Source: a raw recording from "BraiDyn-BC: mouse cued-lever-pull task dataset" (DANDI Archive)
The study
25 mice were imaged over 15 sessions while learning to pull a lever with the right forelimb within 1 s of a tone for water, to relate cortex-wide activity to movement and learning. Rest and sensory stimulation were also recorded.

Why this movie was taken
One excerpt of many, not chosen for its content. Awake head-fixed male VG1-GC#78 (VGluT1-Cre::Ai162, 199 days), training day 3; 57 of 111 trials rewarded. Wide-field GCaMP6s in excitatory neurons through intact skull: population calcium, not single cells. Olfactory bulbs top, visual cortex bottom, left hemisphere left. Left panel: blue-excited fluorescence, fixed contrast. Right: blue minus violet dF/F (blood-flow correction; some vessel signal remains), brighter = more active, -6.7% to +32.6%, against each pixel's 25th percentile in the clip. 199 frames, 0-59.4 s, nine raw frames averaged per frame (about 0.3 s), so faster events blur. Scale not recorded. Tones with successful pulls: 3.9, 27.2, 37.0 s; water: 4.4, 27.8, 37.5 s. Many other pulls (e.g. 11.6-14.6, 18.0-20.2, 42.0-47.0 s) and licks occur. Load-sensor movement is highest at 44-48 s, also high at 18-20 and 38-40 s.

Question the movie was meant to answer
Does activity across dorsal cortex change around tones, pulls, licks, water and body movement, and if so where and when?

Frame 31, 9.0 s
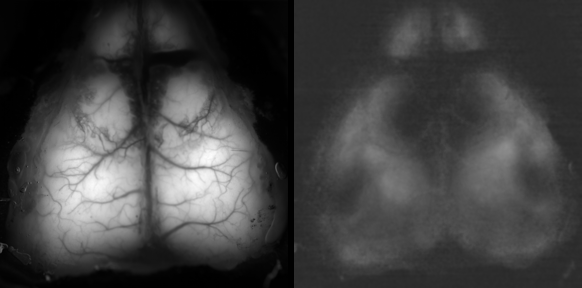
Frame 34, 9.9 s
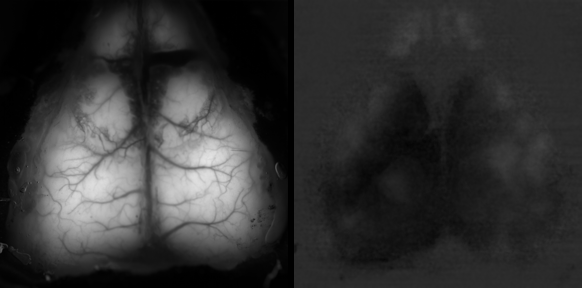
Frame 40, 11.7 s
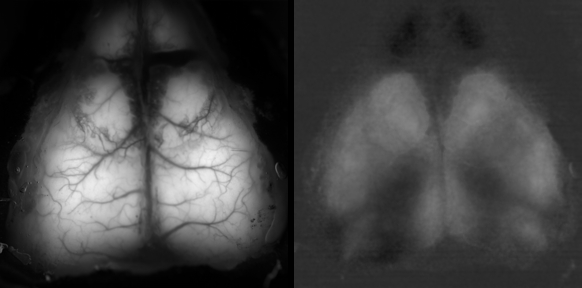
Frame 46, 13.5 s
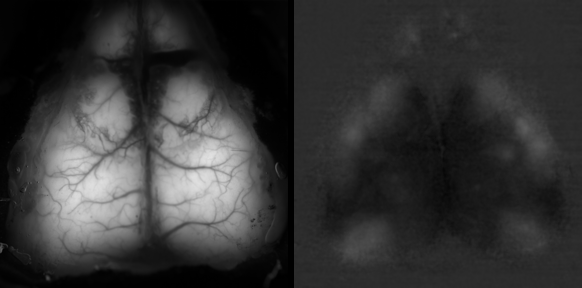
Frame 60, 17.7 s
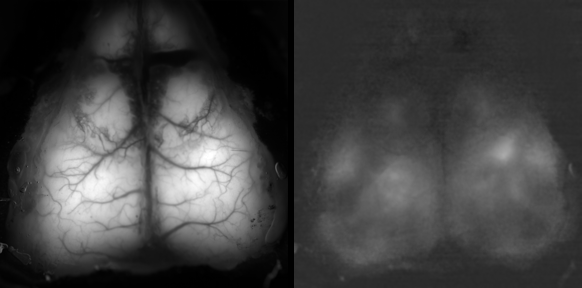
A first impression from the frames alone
Anterolateral cortex lights up about 0.6-1.1 s after licking stops, in several bouts. Frames plus the noted lick times: the strips are faded or weak near the end of licking and bright afterwards on four occasions: last licks near 5.7 s with strips at 6.6 s, 8.4 s with 9.0 s, 12.4 s with 13.5 s, and 29.4 s with 30.0-30.3 s. At 13.5 and 30.3 s they are among the few active cortical populations. The notes treat these separately; together they suggest an offset-locked signal. Established: anterolateral motor cortex takes part in licking, and GCaMP6s lags spiking, but a lag alone does not explain strips that fade during licking and then rise. Inference: swallowing, jaw closure, tongue retraction or a stop signal could drive it. The 8.4 and 12.4 s bouts had no fresh water, so swallowing a new drop is not required. It is absent or weak when vigorous movement follows (17.7, 43.4 s).

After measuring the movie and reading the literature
Face-movement cortex brightens as licking starts
Side strips at the front of the brain brightened at the start of 45 of 54 lick bouts in four mice but after the end of only 18 of 54, so the idea that they signal when licking stops was not supported.

The proposal was that lateral frontal cortex signals the end of licking. It did not hold up: strips rose after the last lick in 18 of 54 bouts from four mice, and at the first lick in 45 of 54.

What was seen is real but rarer than described. In the bouts ending at 5.7 and 29.4 s, both strips fall to about 1% and climb to 5.5% and 7.4%. The rise is in blue light alone and the image is still. At 8.4 s the strips simply rise through a 0.3 s bout. At 13.5 s they are already falling and look bright because everything else dimmed.

The evidence against my own reading comes next. Compared on equal windows, lick onset predicts the strips clearly better than offset in two mice, about equally in this one, and worse in the fourth. Relative to medial frontal cortex, the strips gain after licking in 13 of 14 bouts here, beyond what bout durations predict (p=0.020), though not in the other three mice by that test. On average this comes from medial frontal cortex fading. A session-specific offset signal therefore survives at about 15%. Removing approximate indicator decay did not reveal one: activity was higher after offset in 13 of 54 bouts, with no movie significant.

Is the onset response licking or pulling? Four lick onsets came without a pull and all four rose; pulls without licks rose in 16 of 28. That leans towards licking, on few events.

After water, strips dip and rebound by at least 4.5% in 6 of 11 deliveries, all in two mice. In mouse #87 the trough comes well before licking ends in 3 of 3. I infer that the two striking rises are such recoveries meeting the end of a short bout. But in this mouse the second maxima also fall within about 0.2 s of lever release in all three rewarded pulls, so release is not excluded there. Swallowing and tongue retraction are untested.

Processing matters. Averaging nine frames blurs timing by up to 0.3 s, simple violet subtraction may deepen the dip, and a one-minute excerpt can make two events look like a rule. None of these makes the abrupt 29.7 s step.

Lick-onset activity in this region is known from unit recordings (PMC10255067), and the dataset paper describes secondary motor cortex recovering before primary motor cortex after a pull. I found no report of a lick-offset rise, but these data do not establish one. What is left is a possible second rise during drinking, in two of four mice, worth checking against face video.

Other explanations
1. True offset-locked signal (swallow, jaw closure, tongue retraction, stop), about 15%. For: two clear events; relative rise 13/14 here; absolute S against permuted durations in main p=0.063; offset alignment equal or better in 2 of 4 movies. Against: offset up 18/54; no movie significant for absolute S; deconvolved up 13/54.
2. Lever release, about 5% as a general account. For: in the three rewarded pulls of main, second maxima fall within about 0.2 s of release (2.6, 2.4, 3.1 vs 2.5, 2.2, 3.0 s after water). Against: S after pull offset does not rise in any movie (main 6/18, p=0.91; other3 0/12). Not excluded for rewarded pulls.
3. Blood-flow residue deepening the trough: possible; implied violet is about -4 to -5% at 5.1-5.7 s. It cannot make the 29.4-29.7 s step (blue +5%, violet +0.5%).
4. Display contrast: correct for 13.5 s.
5. Motion: unlikely, sampled frames <=0.02 px.
6. Processing and excerpting: nine-frame averaging can shift apparent onset or offset by up to 0.3 s and hides single licks; changing the time convention did not change the counts' direction. Blue-minus-violet subtraction can under-correct. A 60 s excerpt from a 30 min session can make two events look like a rule; this is a real risk here.

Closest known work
Nearest: PMC10255067 (opened, passages): anterolateral motor cortex units modulated around spontaneous lick onset and by forelimb pulls in mice. Same: region and lick-onset activity. Differs: single units, no wide-field; my word searches found no offset analysis.
PMC12307678 (opened, passages): same dataset, pull-aligned; MOs recovers before MOp/SSp.
PMC6859494 (opened, passages): tjM1 at about 2.1-2.4 mm lateral, 1.5-1.8 mm anterior; location appears consistent, but this movie has no scale.
PMC8285666 (opened, passages): wide-field and spikes; tjM1 transiently suppressed after a whisker cue while licking is withheld. Differs: before licking, not during drinking.
PMC9075950 (opened, passages): Purkinje cells ramp before the last lick, with swallowing raised as a confound and reduced ramping when water is omitted. Differs: cerebellum, before the end.
PMC7332290: abstract only; licking task-evoked GCaMP.
Left as new: at most the dip and second rise after water, 6 of 11 drops in 2 of 4 mice.

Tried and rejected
- Lag-kernel regression: cross-validated R2 negative for main S, so not used to choose; for strip minus medial, lick offset was the best single predictor in main (0.16), against my reading.
- Peak-time spread from onset vs offset: biased by the search window; replaced by equal-window alignment, which is mixed across mice.
- Strip-template correlation: circular for the main movie; elsewhere the maximum is 0.73, in rest of the same mouse with no licks (6.6-7.2 s), so the pattern is not specific to licking.
- Lever release over all pulls: no rise.
- Pulls without licks in the two same-mouse sessions: 2/5 and 9/13 up, p=0.70 and 0.21.
- Literature: 7 searches found no dorsal-cortex lick-offset rise; weak evidence of absence.

